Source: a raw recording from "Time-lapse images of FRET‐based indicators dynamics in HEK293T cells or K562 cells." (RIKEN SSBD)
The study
Clustered protocadherins are cell-surface adhesion proteins involved in neuronal self-recognition. Live human HEK293T cells carrying a FRET donor or acceptor in the protocadherin ectodomain were mixed and imaged 24 h later. The collection compares original with optimized linkers, and matched with mismatched protocadherin pairs.

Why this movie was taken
It is one of several recordings of a mismatched pair with optimized linkers. Donor cells express mouse γB2 with EC2-EC3 from γA3, with mTurquoise2 in EC1; acceptor cells express γB2 with Venus in EC5. Both proteins lack the intracellular domain. Top, cyan: donor (405 nm excitation). Bottom, yellow: acceptor excited directly at 515 nm, not a FRET channel. Both panels show the same 27.6 x 7.2 µm field, one confocal plane, 60 frames about 1.03 s apart (0 to 61.0 s). Between frames 10 (9.4 s) and 11 (10.5 s), a 515 nm pulse was aimed at an undrawn 2.8 µm circle, about 24% from the left and 37% from the top of each panel, to bleach Venus. Images are lightly smoothed and enlarged, with fixed contrast per channel and no drift or fading correction; the brightest acceptor pixels saturate.

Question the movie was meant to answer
Does donor brightness at the targeted spot change after the acceptor pulse, or not, for this pair?

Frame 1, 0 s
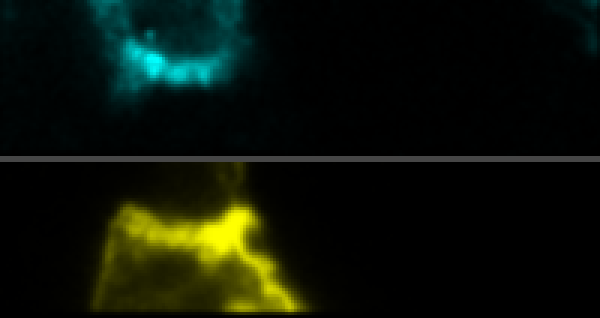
Two HEK293T cells meet here, each carrying half of a FRET pair on its surface. Clustered protocadherins normally recognise matching partners on the facing membrane by pairing antiparallel through EC1-EC4, with EC2-EC3 contributing much of the specificity. A bound pair should bring mTurquoise2 in donor EC1 close to Venus in acceptor EC5, so Venus would drain donor excitation. Bleaching Venus should then brighten the donor locally. Here the donor's γA3 EC2-EC3 faces γB2, so little binding, and little or no unquenching, is expected. Without intracellular domains, the proteins probably reach the surface more readily, as reported for related constructs.

Before the pulse, the donor cell's mTurquoise2 outlines its membrane and is strongest, though patchy, where it faces the acceptor cell. Venus forms a band at the corresponding position, brightest at the corner farther from the target, and continues down the acceptor cell's free sides. The two membranes therefore appear apposed, and the target lies on the contact near the brightest donor patch. This enrichment does not prove binding: endogenous adhesion, folded membrane or uneven expression could also cause it. One donor image cannot reveal quenching; the bleach must test that.

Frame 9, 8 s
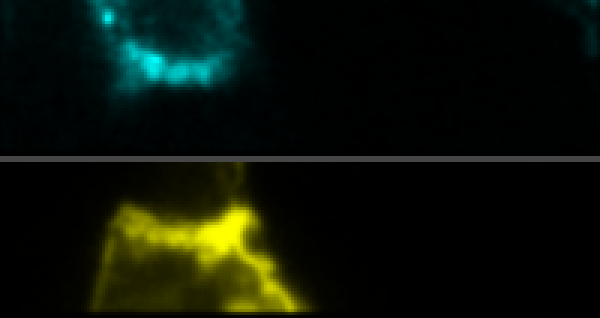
The contact itself holds steady, which gives a usable pre-bleach baseline: the donor patches keep their places and relative brightness along the interface, and Venus on the acceptor side keeps its distribution with at most slight fading. Neither membrane visibly slides or detaches over these 8 s.

What moves is cargo in the donor cell. A bright mTurquoise2 punctum appears near the donor's side edge by about 3 s and shifts roughly half a micrometre toward the contact, about 0.1 µm/s. It is probably a vesicle carrying the protocadherin, though a mobile membrane fold is possible, and the direction alone cannot distinguish secretory from endocytic traffic. A dimmer punctum inside the cell first drifts away from the contact, then is lost by 8 s, perhaps by leaving the focal plane.

The bright punctum matters for the test: it still lies outside the target, but donor signal carried into the target could later mimic unquenching.

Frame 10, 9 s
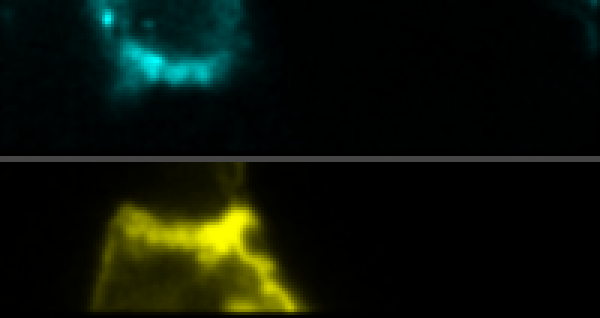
The contact is essentially unchanged in this last view before the pulse. The mTurquoise2 patches keep their places along the donor membrane, and Venus still lines the acceptor side. Their slight brightness differences, including a marginally stronger Venus band mid-contact, are no larger than frame-to-frame flicker. Because no acceptor has been bleached yet, this stability says nothing about binding, but it sets the reference for any donor change.

In the donor cell, the bright punctum has paused near the side edge, so its earlier shift was not sustained transport toward the contact. A dim punctum is visible again inside the cell, roughly where the earlier one had been. This fits a vesicle moving in and out of the focal plane, though it could be a different one. It lies close to the target's inner edge, so it, more than the bright punctum, could add donor signal there without any unquenching.

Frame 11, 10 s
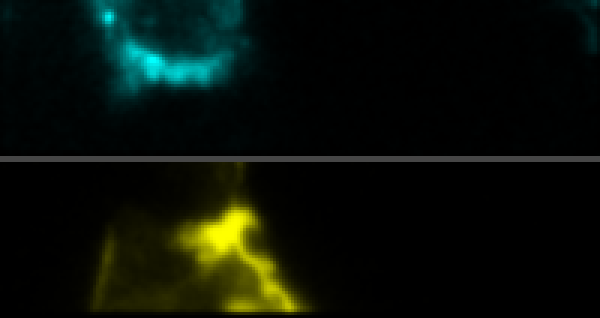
The 515 nm pulse has destroyed about 85% of the Venus signal in the target, across the target-side half of the contact, so any donor protocadherin bound there has lost most of its energy acceptors. The acceptor membrane is presumably still in place but dark, while the far corner stays bright. Dimming extends into the nearby cytoplasm and the upper part of the adjacent free side, probably from bleaching light beyond the focal plane and circle edge. Little unbleached Venus has entered within this first second.

Across the membrane, mTurquoise2 shows no jump of the kind a bound pair gives: in matched-pair recordings of the same collection the targeted donor brightens by about 20-50% at this step. Here the target gains about 3%, barely above the usual frame-to-frame change and mainly at the outer end of the contact, and neighbouring membrane gains 1-2% as well. The brightest patch, inside the target, rises by only about 1%. FRET relief should be essentially immediate, so this favours little trans pairing by the mismatched EC2-EC3, as expected. One noisy frame cannot exclude weak unquenching. The bright punctum remains outside the target, so it does not confuse this comparison.

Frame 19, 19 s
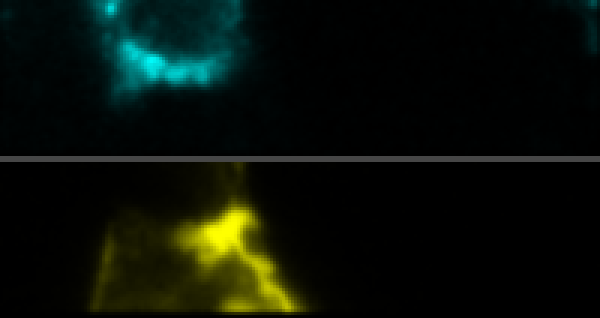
The donor protocadherin shows at most a trace of relief from quenching, even though most of its potential acceptors have been dark for 9 s. mTurquoise2 across the target averages about 4% above its level just before the pulse, while the donor patch farthest from the target loses about 5%. The gain is strongest at the contact's outer end, where the donor outline also moves slightly outward, so weak FRET and membrane movement cannot be told apart. It is far below the 20-50% rise of matched pairs in the same collection, which supports few γA3-type and γB2 ectodomains pairing closely across the gap.

The acceptor cell refills the bleached membrane only marginally: about 4% of the lost Venus returns, mostly within the first 5 s, and the bright far corner keeps its border to within about 0.1 µm. Freely diffusing membrane protein would usually blur that border over micrometres in this time, so much of this pool seems slow. Matched contacts refill just as poorly, so the slowness need not come from trans binding. Cis association, crowding or trapping in folded membrane could explain it.

In the donor cell, the bright punctum retreats about 0.4 µm along the side edge, away from the contact, so it adds no signal to the target.

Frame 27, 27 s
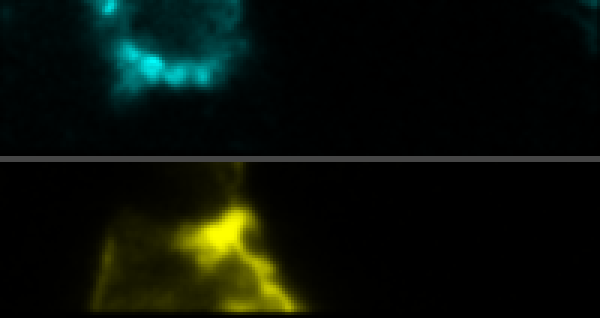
The donor protocadherin shows no further sign of release from quenching 17 s after the pulse. mTurquoise2 in the brightest contact patch, inside the target, is at its pre-pulse level, and the target as a whole stays about 3% above it without growing. The donor patches look somewhat rounder and better separated by 27 s, but those outside the target change too. Local clustering, small membrane shape changes or a slight focus shift could explain this; unquenching should instead have appeared as an immediate step at the target. The mismatched pair therefore still shows no substantial close trans pairing.

The acceptor cell has not rebuilt its Venus pool: the small early return has levelled off near 4% of what was lost, as if only a minor mobile fraction could enter. The far corner keeps its sharp border, which supports a largely immobile or slowly exchanging pool there.

In the donor cell, the bright punctum has reached the field edge and hovers within about 0.3 µm of it, leaving the target measurement undisturbed.

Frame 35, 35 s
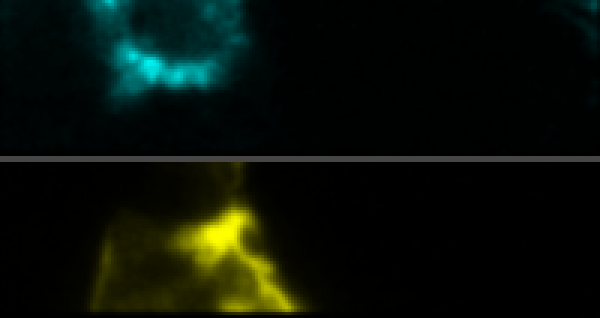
The donor protocadherin remains unresponsive 25 s after its potential acceptors were bleached. mTurquoise2 across the target is back at its level just before the pulse, while the contact outside it has faded by about 5%, so this mismatched pair still gives no clear sign of close trans pairing. The rounder donor patches noted at 27 s blur together within a second and partly separate again later, so that look was flicker or slight focus change, not clustering.

In the donor cell, the bright punctum holds near the side edge until about 32 s, then within a second loses about a quarter of its peak as it sits across the field edge, where a bright spot remains at 35 s. The vesicle has most likely moved partly out of the field; nothing shows it fusing or dispersing.

The acceptor cell's bleached corner is no brighter than at 27 s, so entry along the free side is not detectable. The contact stays mostly dark beside the sharp-edged bright pool, so exchange remains slow.

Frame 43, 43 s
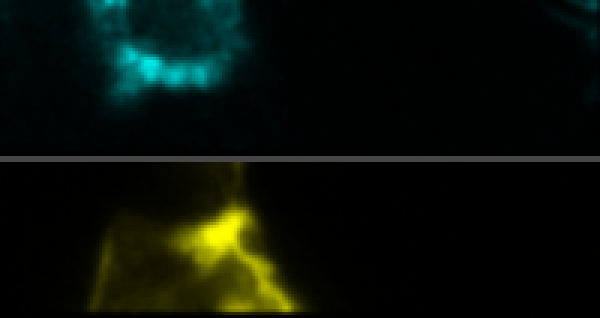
The contact has settled into a slowly fading steady state, and the donor protocadherin still shows no relief from quenching 33 s after the pulse. The mTurquoise2 patch inside the target stays the brightest but, like the patches outside it, dims by a few per cent over these 8 s, as repeated 405 nm imaging would cause. The neighbouring patches keep their places along the membrane and merge or separate slightly from frame to frame.

The acceptor cell helps validate this negative result. The bleached membrane has regained only about 5% of its lost Venus, so fresh acceptors are not hiding donor unquenching by replacing the bleached ones. The bright far-corner pool fades a little too but keeps its border, as expected for protein that is trapped, crowded or slow to exchange.

No bright donor punctum enters the target. Weak or rare pairing, below the noise, remains possible.

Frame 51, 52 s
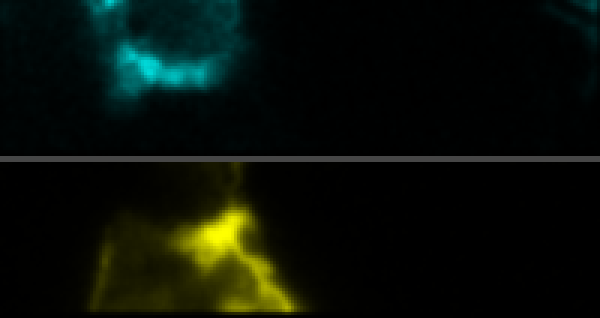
The contact stays in its slowly fading state, and 42 s after the pulse the donor protocadherin still shows no relief from quenching. The mTurquoise2 patch inside the target remains the brightest. The target is now about 8% dimmer than just before the pulse and the contact outside it about 12% dimmer, so fading from repeated 405 nm exposure is the likeliest cause, although the contact has also shifted by about 0.2 µm. Uneven fading could mask or mimic a gradual gain, but not the immediate step expected when Venus was destroyed.

In the acceptor cell, the bleached membrane stays nearly free of Venus, with about 5% of the loss regained. The bright far-corner pool keeps its border, but its tip is almost a fifth dimmer than just after the pulse, without a matching gain next door. Imaging fading, perhaps with a slight shift of the corner, explains this better than protein spreading into the bleached zone, and the pool still behaves as trapped or slowly exchanging. Neither cell visibly pulls away, so lost apposition is not an obvious cause of the missing response.

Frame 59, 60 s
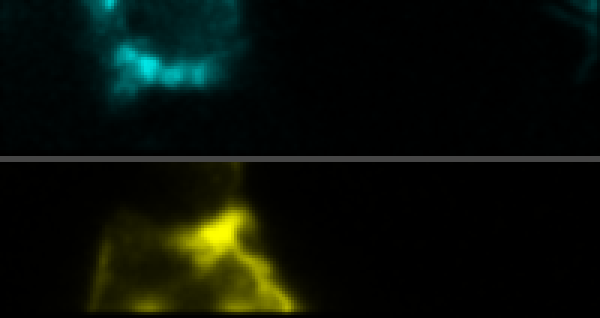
The donor protocadherin reaches 50 s after the pulse with no step of unquenching, only slow fading: mTurquoise2 is about 7% below its level just before the pulse in the target and about 15% below it along the rest of the contact. The patches look slightly crisper at 60 s, but those inside and outside the target sharpen together, so flicker or focus explains this. For this mismatched pair, the test detects no substantial close trans pairing at the target; weak or rare pairing stays possible, because the target's slightly better persistence could reflect either a trace of FRET or membrane movement.

What changes is inside the acceptor cell. A Venus-rich structure, over a micrometre wide, brightens from about 55 s at the field edge, roughly 4 µm from the target. It is probably an endosome cluster or secretory compartment carrying protocadherin into view or focus. It does not reach the contact. The bleached membrane stays mostly dark, with a little more Venus creeping in beside the bright pool.

A thin, mTurquoise2-positive process, probably from another donor cell and slowly emerging since about 30 s, is clearer far from the contact, where it cannot affect the measurement.

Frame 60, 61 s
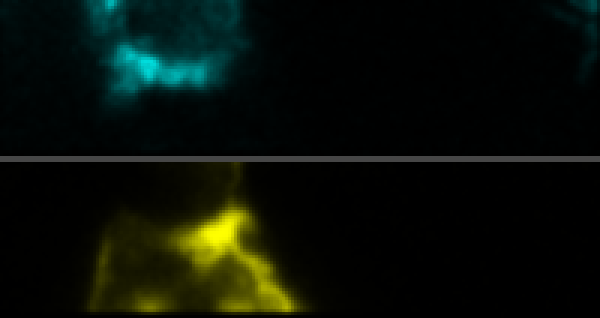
The contact does not visibly change in this last second, and the donor protocadherin still shows no clear relief from quenching 51 s after the pulse. The crisper mTurquoise2 patches of 60 s soften and partly merge again, which supports flicker or focus rather than reorganisation of the protein.

In the acceptor cell, the bleached membrane has regained only about 8% of its lost Venus and the far-corner pool keeps its border, so exchange remains too slow to refill the site. The Venus-rich compartment at the field edge brightens slightly further without advancing toward the contact.

A faint Venus line runs from the bright corner along the donor cell's side, as it has since the start. It is possibly a thin acceptor-cell protrusion, and it lies outside the target.

The movie therefore ends with no more than a few per cent of possible unquenching. Matched pairs bleached the same way in this collection brighten by about 20-50% at once, and another mismatched recording gains only 2-3%, so the test can detect pairing and finds little between γA3-type and γB2 recognition domains.

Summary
Two HEK293T cells meet with mismatched protocadherin recognition domains: γA3 EC2-EC3 on the donor, γB2 on the acceptor. Close antiparallel pairing should let Venus in acceptor EC5 quench mTurquoise2 in donor EC1, so destroying Venus should brighten the donor at once.

From 0 to 9.4 s, both proteins line the apposed membranes in stable patches that fade by about 5%, while a donor punctum, probably a vesicle, shifts along the donor's side edge. By 10.5 s, the pulse has removed about 85% of the Venus in the target, but the donor there gains only about 3%. For about 10 s the target stays some 4% above its level just before the pulse while the farthest donor patch dims; then the whole contact fades, less inside the target (about 7%) than outside (about 15%). The acceptor membrane regains about 4% of its lost Venus early and 8% by the end, and the bright far-corner pool keeps its border. The donor punctum retreats and sits across the field edge from about 33 s. From about 55 s, a Venus-rich compartment appears inside the acceptor cell at the field edge, away from the contact.

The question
Donor mTurquoise2 at the target does not visibly change after the acceptor pulse; measured, it rises by only 3-4%. Comparing 9.4 s with 10.5 s is the key test: Venus collapses, yet the brightest donor patch rises by about 1%. In three matched-pair recordings from the same collection the same step is about 20-50%, and in another recording of this mismatched pair it is 2-3%.

The movie therefore answers clearly that there is no unquenching of the size a matched pair gives. It answers only partly whether pairing is absent: the small rise slightly exceeds ordinary fluctuation, is strongest at the contact's outer end where the donor outline also moves, and could be weak FRET, movement or focus. The result fits little close trans pairing, as expected from the strictly homophilic binding of isolated ectodomains (PMC8901172).

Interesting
1. Both proteins are concentrated at the contact with almost no unquenching. Endogenous adhesion, folded membrane or cis assembly might gather them without close trans pairing. The enrichment is clear; its cause is uncertain. A membrane dye with an unrelated surface protein would test folding, and cis-interface mutants would test cis assembly.

2. Venus barely refills the bleached membrane in 51 s. Matched contacts in the collection refill equally poorly, so trans binding is not needed to explain it. The acceptor protein may be crowded, trapped or cis-associated, even without its intracellular domain. I am confident that refilling is slow, but less so about the cause; saturation could hide losses from the bright pool. Longer FRAP at contacts and free membrane, with cis mutants, would separate these.

3. Both cells contain mobile or newly visible protocadherin-rich structures: the donor punctum and the late Venus compartment. They could be secretory or endocytic, but focus shifts may explain their appearance. I am moderately confident they are intracellular. Rab5, Rab11 and Golgi markers with volumetric imaging would identify them, and surface-antibody uptake would show endocytosis.

